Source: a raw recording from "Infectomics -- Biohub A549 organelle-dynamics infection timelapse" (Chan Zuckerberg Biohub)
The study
Live A549 human lung adenocarcinoma cells carrying fluorescent reporters are imaged on the Mantis label-free and light-sheet microscope, to follow organelles with and without flavivirus infection. With this marker the archive holds 16 Zika fields (well B2) and 4 uninfected fields (well A2).

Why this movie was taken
It is one field of well B2, Zika virus at MOI 5, from a systematic collection; it was not chosen for what it shows. Left: fluorescence, green = SEC61B (endoplasmic reticulum; inferred from the plate name and signal pattern, as the archive labels the wells G3BP1), magenta = pAL17, a viral infection reporter. From general knowledge, not the record, such sensors are anchored in the endoplasmic reticulum and are designed to move into the nucleus once cut by the viral protease. Right: label-free phase, same field, one plane. 67 frames, 30 min apart, 3 to 36 h after infection (archive's clock); 0.227 µm per pixel. Fluorescence is a projection that may miss part of the cell depth, gamma 0.7, fixed contrast; bright parts can saturate. No correction for bleaching, drift or focus. Fields of one well may overlap.

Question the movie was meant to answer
Do the distribution of the reporter, the endoplasmic reticulum and the cells' shape change over the recording, and if so when and in which cells?

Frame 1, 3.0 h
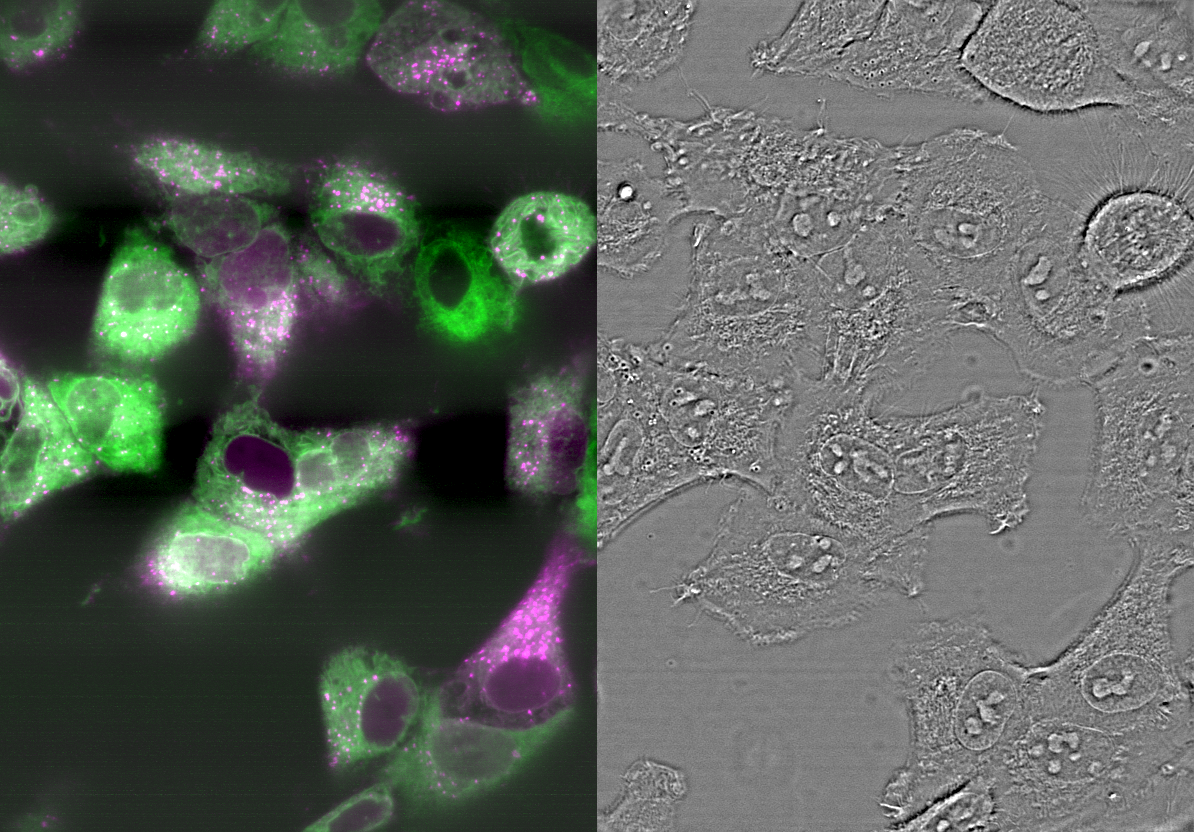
These A549 lung epithelial cells are at the start of a possible Zika takeover, and their endoplasmic reticulum (ER) is where it would play out. SEC61B, part of the translocon that threads new proteins into the ER, marks that membrane: a cytoplasmic network continuous with the nuclear envelope. In other work, Zika translates its polyprotein on the ER, cuts it partly with the NS2B-NS3 protease and remodels the membrane into replication sites. pAL17 should report that protease by moving from ER to nucleus, so the movie tests when, and in which cells, this happens and whether ER and shape change follow.

At 3 h the cells look largely healthy: most are flat and spread, with smooth nuclear outlines and distinct nucleoli in phase, and SEC61B spreads as mesh and nuclear rims without an obvious compact mass. One rounded cell held by radiating retraction fibres, its ER excluded from an irregular centre, is probably in mitosis. Reporter levels vary widely. Much of pAL17 sits in cytoplasmic puncta, perhaps aggregates or lysosomes, yet several nuclei already hold diffuse signal, one clearly. That is early for abundant viral protease, so it may be baseline leakage; infection must be judged by each cell's change.

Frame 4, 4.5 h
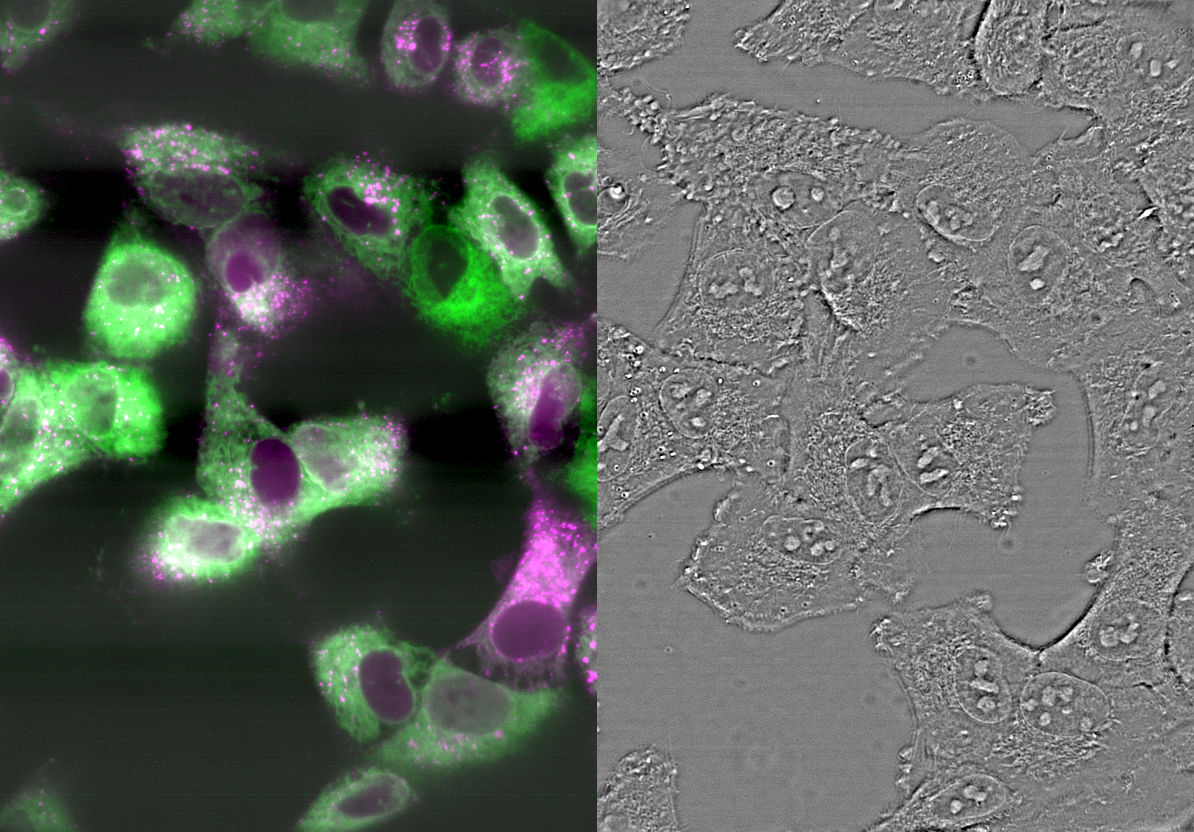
At this stage the cell cycle, not Zika, drives the clearest changes: two cells complete mitosis. The rounded cell seen at 3 h was indeed mitotic. It divides by 3.5 h, and by 4 h its daughters have flattened, with SEC61B-marked ER again outlining interphase-like nuclei. A second cell near the upper edge, already rounding at 3 h, excludes ER from a central plate at 3.5 h, blebs through division at 4 h and leaves two daughters by 4.5 h. Both inherit pAL17 puncta. Nuclear reporter in these daughters need not mean protease activity, since open mitosis may let it mix before import resumes.

Elsewhere, the brightest reporter nucleus was nuclear from the start and mainly changes shape and position. Two other nuclei gain a more concentrated pAL17 region, but overlying ER or a focus shift could explain that. The ER remains reticular without a new compact mass, so nothing yet points clearly to infection.

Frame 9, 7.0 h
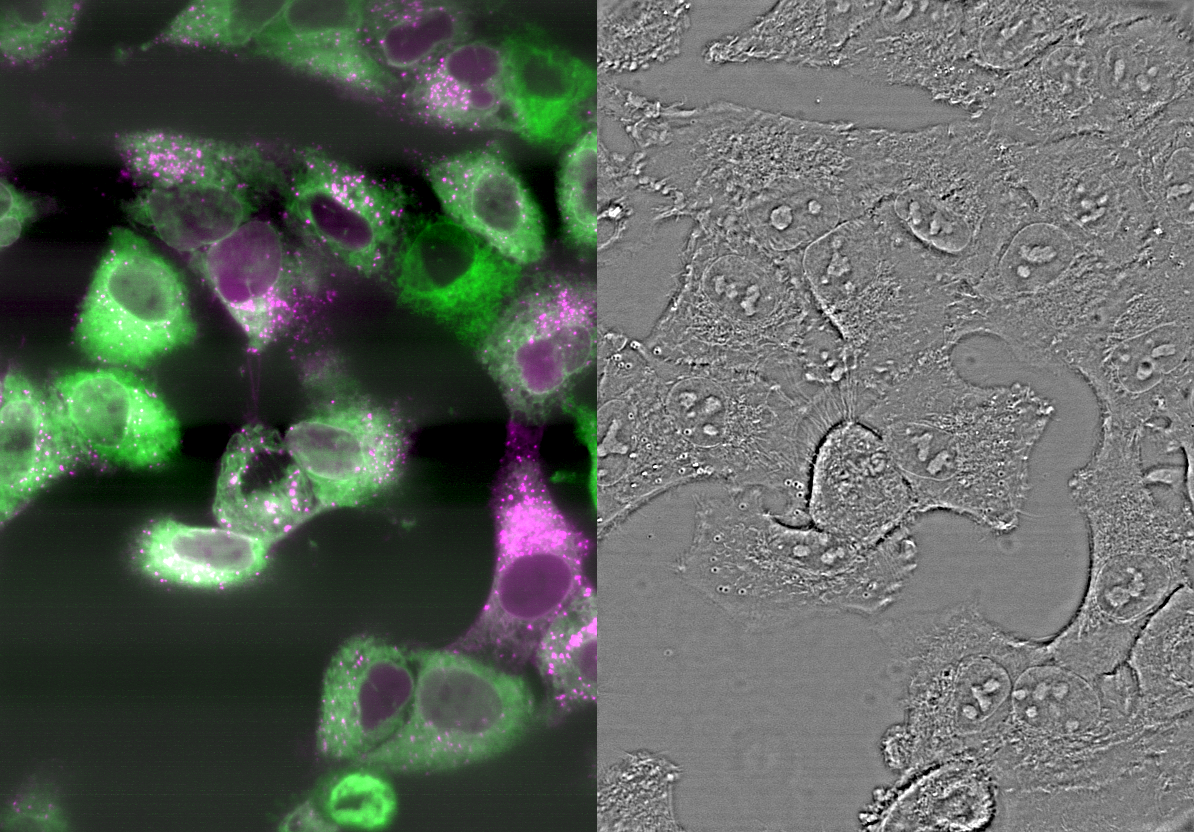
Cell division still sets the pace, and it now shows that nuclear pAL17 can be lost without any change in infection. In the central cell, the reporter fills an intact nucleus through 6.0 h. By 6.5 h that pool has vanished, the nucleoli are gone and SEC61B-marked ER lies in patches around dark gaps, so the nuclear envelope has probably broken down and released soluble reporter. The cell is still spread then; by 7.0 h it has rounded on retraction fibres, with ER and puncta ringing an irregular chromosome region. A second cell at the lower edge has been round since about 5.5 h, probably also mitotic, but is undivided.

The two upper daughters complete the cycle: their nuclei enlarge and now hold clear, diffuse pAL17, with puncta beside them. Import after mitosis explains this without requiring viral protease, though it does not exclude it. The uneven reporter nucleus above the dividing cell now looks more evenly filled, favouring overlying ER or focus over new cleavage. Elsewhere the ER stays reticular.

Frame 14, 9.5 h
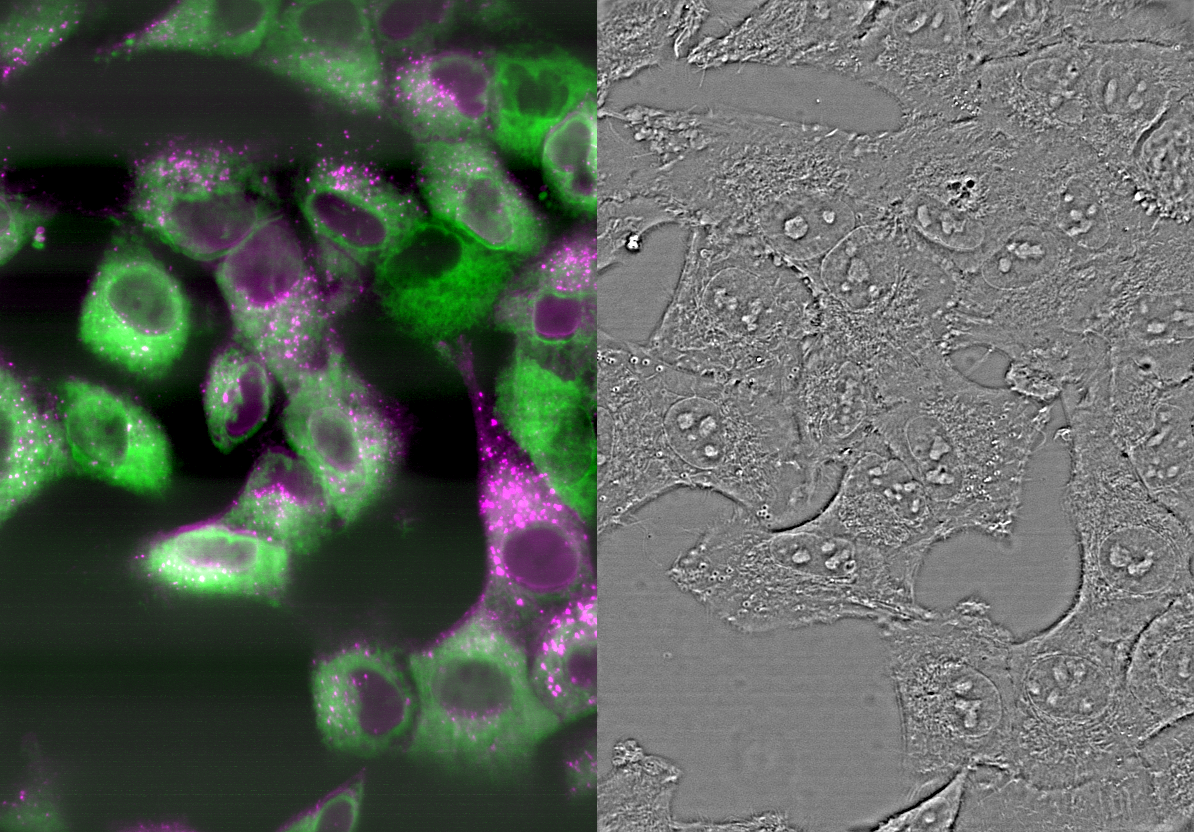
The central cell completes mitosis, and its daughters show how quickly pAL17 can return to the nucleus without clear evidence of new viral cleavage. They have separated by 7.5 h, with blebbing edges and ER patches around chromosome regions. By 8.0 h SEC61B again outlines their nuclei and diffuse reporter has reappeared inside; through 9.5 h they spread, with puncta clustered beside each nucleus. The mother already held nuclear pAL17 before its envelope opened, so the simplest explanation is reimport of an existing soluble pool once the envelope closed. Both daughters' nuclei are indented from the start, the hollow facing the puncta.

The ER-bright round cell at the lower edge is still undivided at 7.5 h and gone from view by 8.0 h. The slender cell left there is its neighbour, present since 3.0 h, not a daughter.

Elsewhere, the reporter-rich cell narrows its long process as neighbours shift, consistent with migration. Another reporter nucleus alternates between clear and hazy, again favouring overlap or focus. The ER forms no new lasting compact mass, so infection remains unproven.

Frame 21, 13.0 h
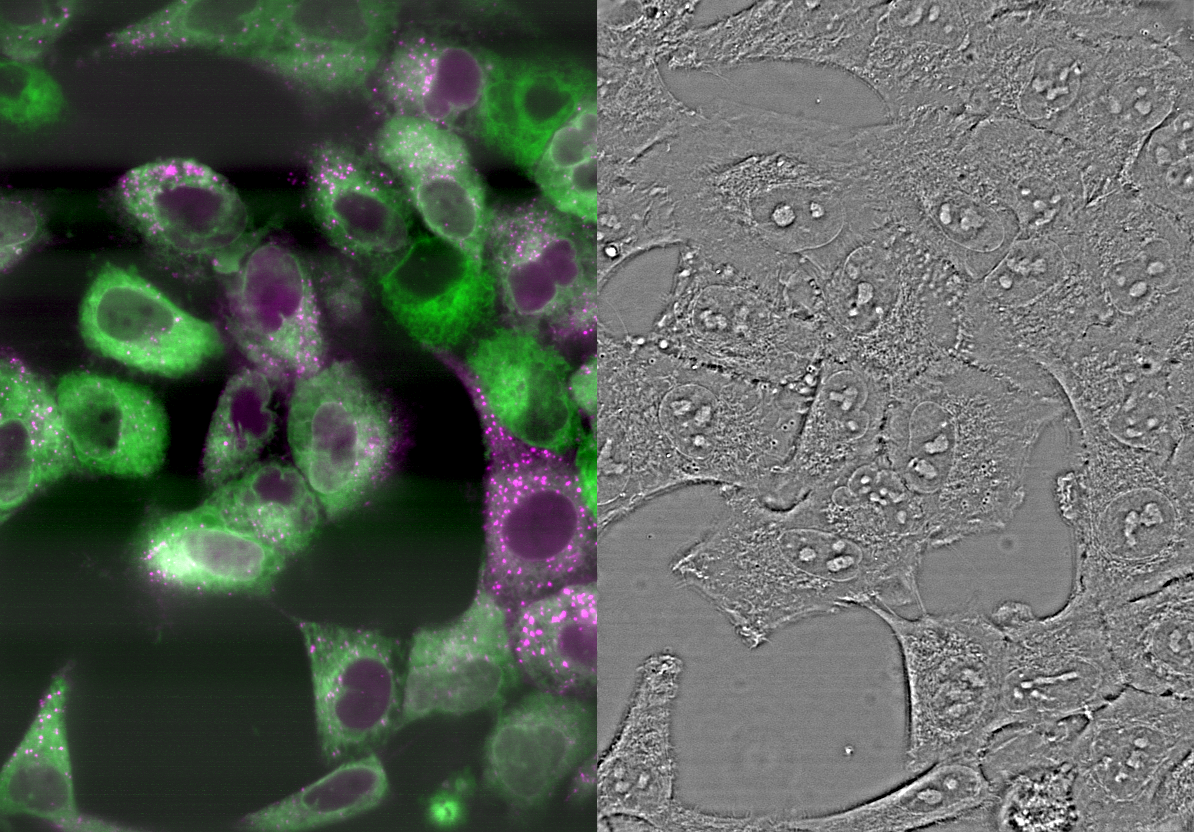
Cell division still explains the clearest changes. The ER-rich lower cell, spread at 10.0 h, draws in by 10.5 h as SEC61B leaves dark gaps around its centre, then retracts around an ER-free chromosome region at 11.0 h. By 12.0 h it has become two cells, which flatten and regain nuclear outlines by 13.0 h. Neither gains a strong nuclear pAL17 pool. Their mother had only a hazy nucleus, supporting the view that earlier daughters inherited soluble reporter rather than gaining it through mitosis.

In the reporter-rich cell, crowded puncta beside the nucleus scatter through the cytoplasm as it shortens its process and widens. Its nucleus was already positive, so this suggests organelle redistribution rather than new cleavage.

An ER-bright body re-enters at the lower edge at 11.0 h beside the same slender cell, probably the cell that was round there until 7.5 h. It shrinks into a granular remnant, probably dying after a failed mitosis; its infection status is unknown. The small daughters of the 7.5 h division keep lobed nuclei around a puncta-rich, probably centrosomal zone. Adherent cells elsewhere keep a reticular ER.

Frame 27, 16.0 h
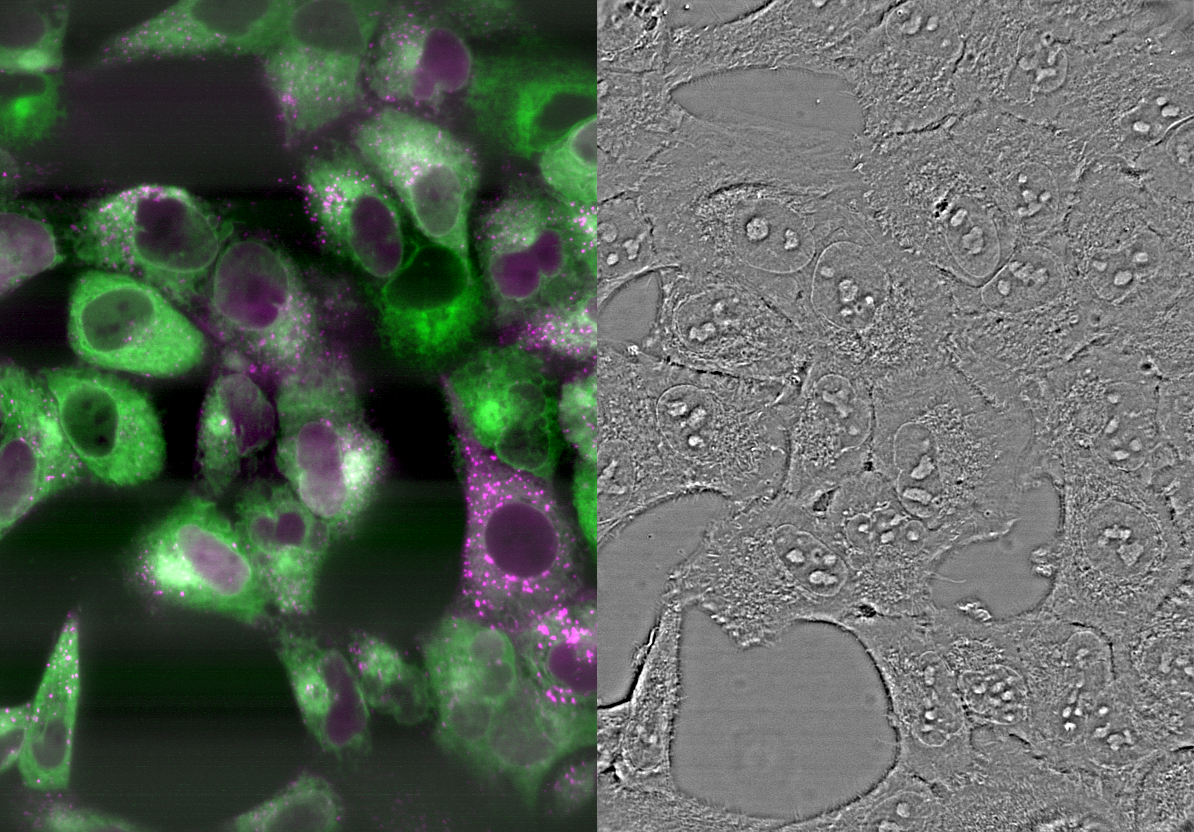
The ER now begins to reorganise beside interphase nuclei, the first change that fits Zika replication better than the cell cycle. In the large cell between the two small daughters of the 7.5 h division and the open gap (the central cell from here on), SEC61B-marked membrane gathers beside the nucleus from about 13.5 h into a dense mass that brightens through 16.0 h, with pAL17 concentrated alongside it. Its nuclear pAL17, level for hours, starts to climb from about 15 h, as viral cleavage would predict. The ER-rich neighbour of the reporter-rich cell forms its own compact focus by about 14.5 h, without nuclear gain yet. In other work, Zika concentrates ER into perinuclear replication compartments that rise from about 16 h (PMC10754076), so this probably marks infection. ER stress or cell thickening could look similar.

Below them, a spread cell loses its nuclear reporter by 13.5 h, rounds at 14.0 h and becomes two daughters by 15.0 h. Nuclear pAL17 returns clearly in one daughter by 15.5 h but stays hazy in the other, consistent with reimport; by 16.0 h both already gather ER beside the nucleus. The reporter-rich cell keeps dispersed puncta without an ER mass.

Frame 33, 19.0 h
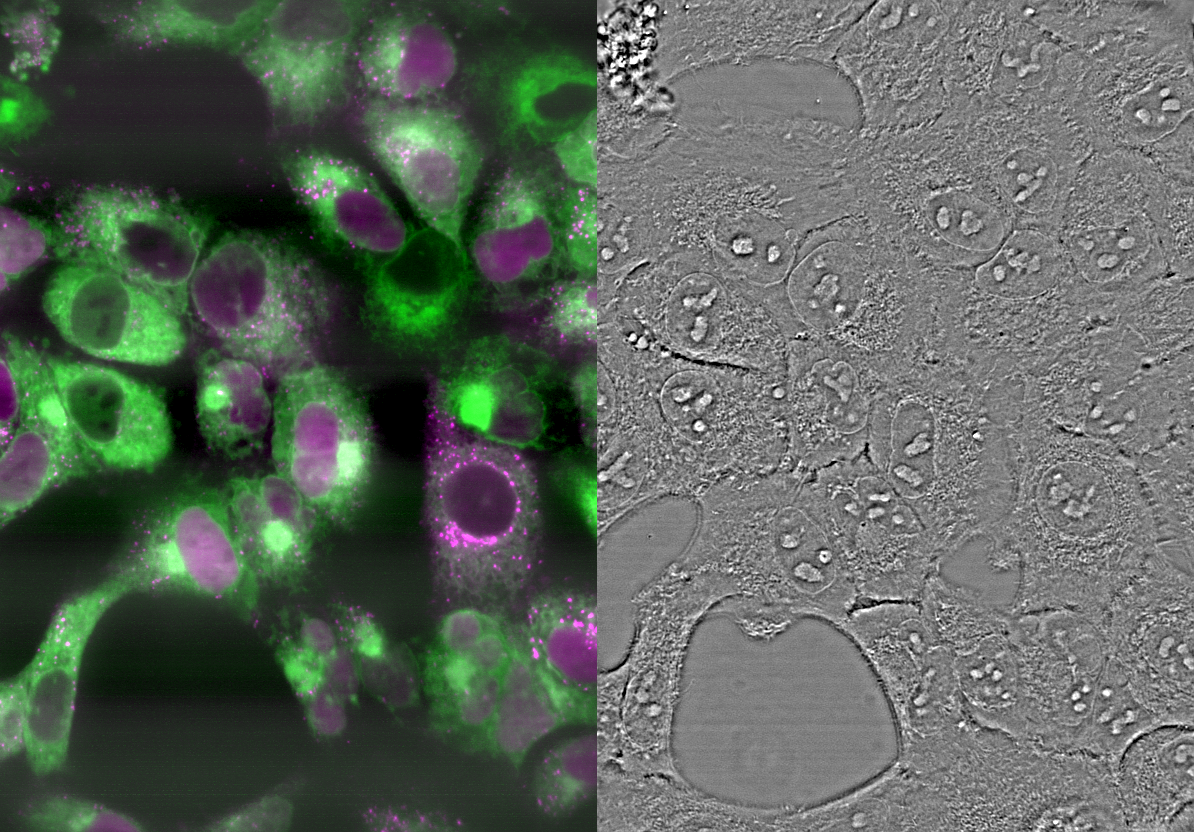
ER compaction is spreading through interphase cells and nuclear pAL17 now rises with it, strengthening the case for Zika replication. The two small daughters of the 7.5 h division both compact: the one below the central cell tightens SEC61B-marked membrane into a bright ball by 18.0 h, its sister builds a rounded, ring-like mass by 19.0 h. Both daughters of the 15.0 h division hold dense foci by 17.5 h, and the reporter-rich cell's neighbour condenses a sharp-edged body. From about 16 to 18 h nuclear reporter climbs in most of these cells and in the oval nucleus bordering the large gap; the central cell's reaches more than twice its 13 h level. Neighbouring nuclei stay flat, so a focus shift is an unlikely cause. Masses sit in nuclear hollows, but the small cells' nuclei were notched before any mass formed, so pressure from the mass need not have made the dent.

The reporter-rich cell gathers puncta around its nucleus by 19.0 h without an ER mass or nuclear gain. Two adjacent ER-rich cells stay evenly reticular with little nuclear reporter, so the response is asynchronous.

At 19.0 h a granular, fragmented body appears at the upper corner, probably a dying cell of unknown infection status.

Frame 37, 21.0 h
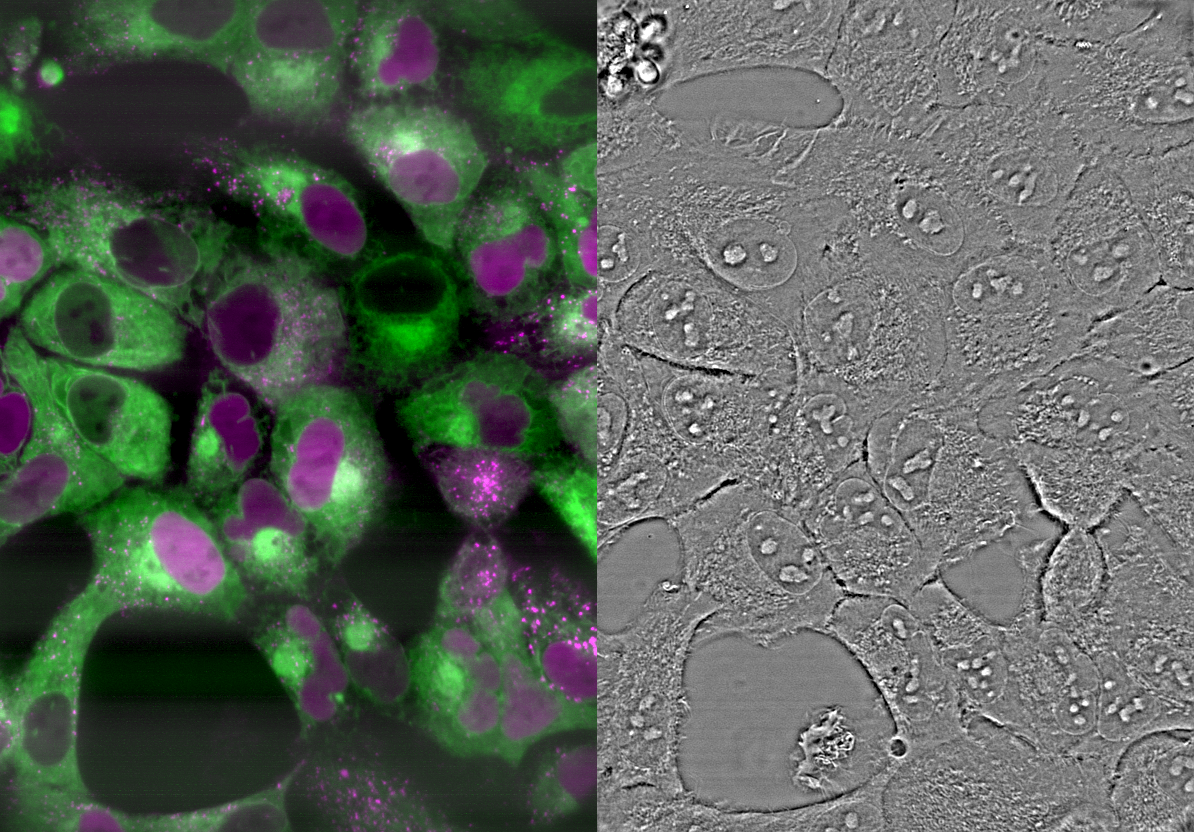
The reporter-rich cell leaves interphase and divides. Its nuclear outline breaks up by 19.5 h, a chromosome plate lies in an ER-free region at 20.0 h, and two daughters have separated, except for a thin link, by 20.5 h. They flatten by 21.0 h, with puncta clustered centrally in the upper one. The perinuclear clustering of puncta just beforehand was therefore probably a prelude to mitosis.

In neighbouring cells the ER masses persist but remodel. The small cell beside the central one loses its ring-like form as its ER mass shrinks; the cell below keeps a compact ball in the hollow of its lobed nucleus. The dense body in the dividing cell's neighbour loosens as that cell spreads by 21.0 h. All three nuclei now stand clearly above their level of a few hours ago in pAL17. Reduced ER overlap may exaggerate single frames, but the gain is sustained and shared with the central and oval nuclei, so viral cleavage is the better explanation. The two ER-rich cells stay reticular, their nuclear reporter still falling.

In the upper corner, the fragmented body resolves into round vesicles, consistent with apoptosis.

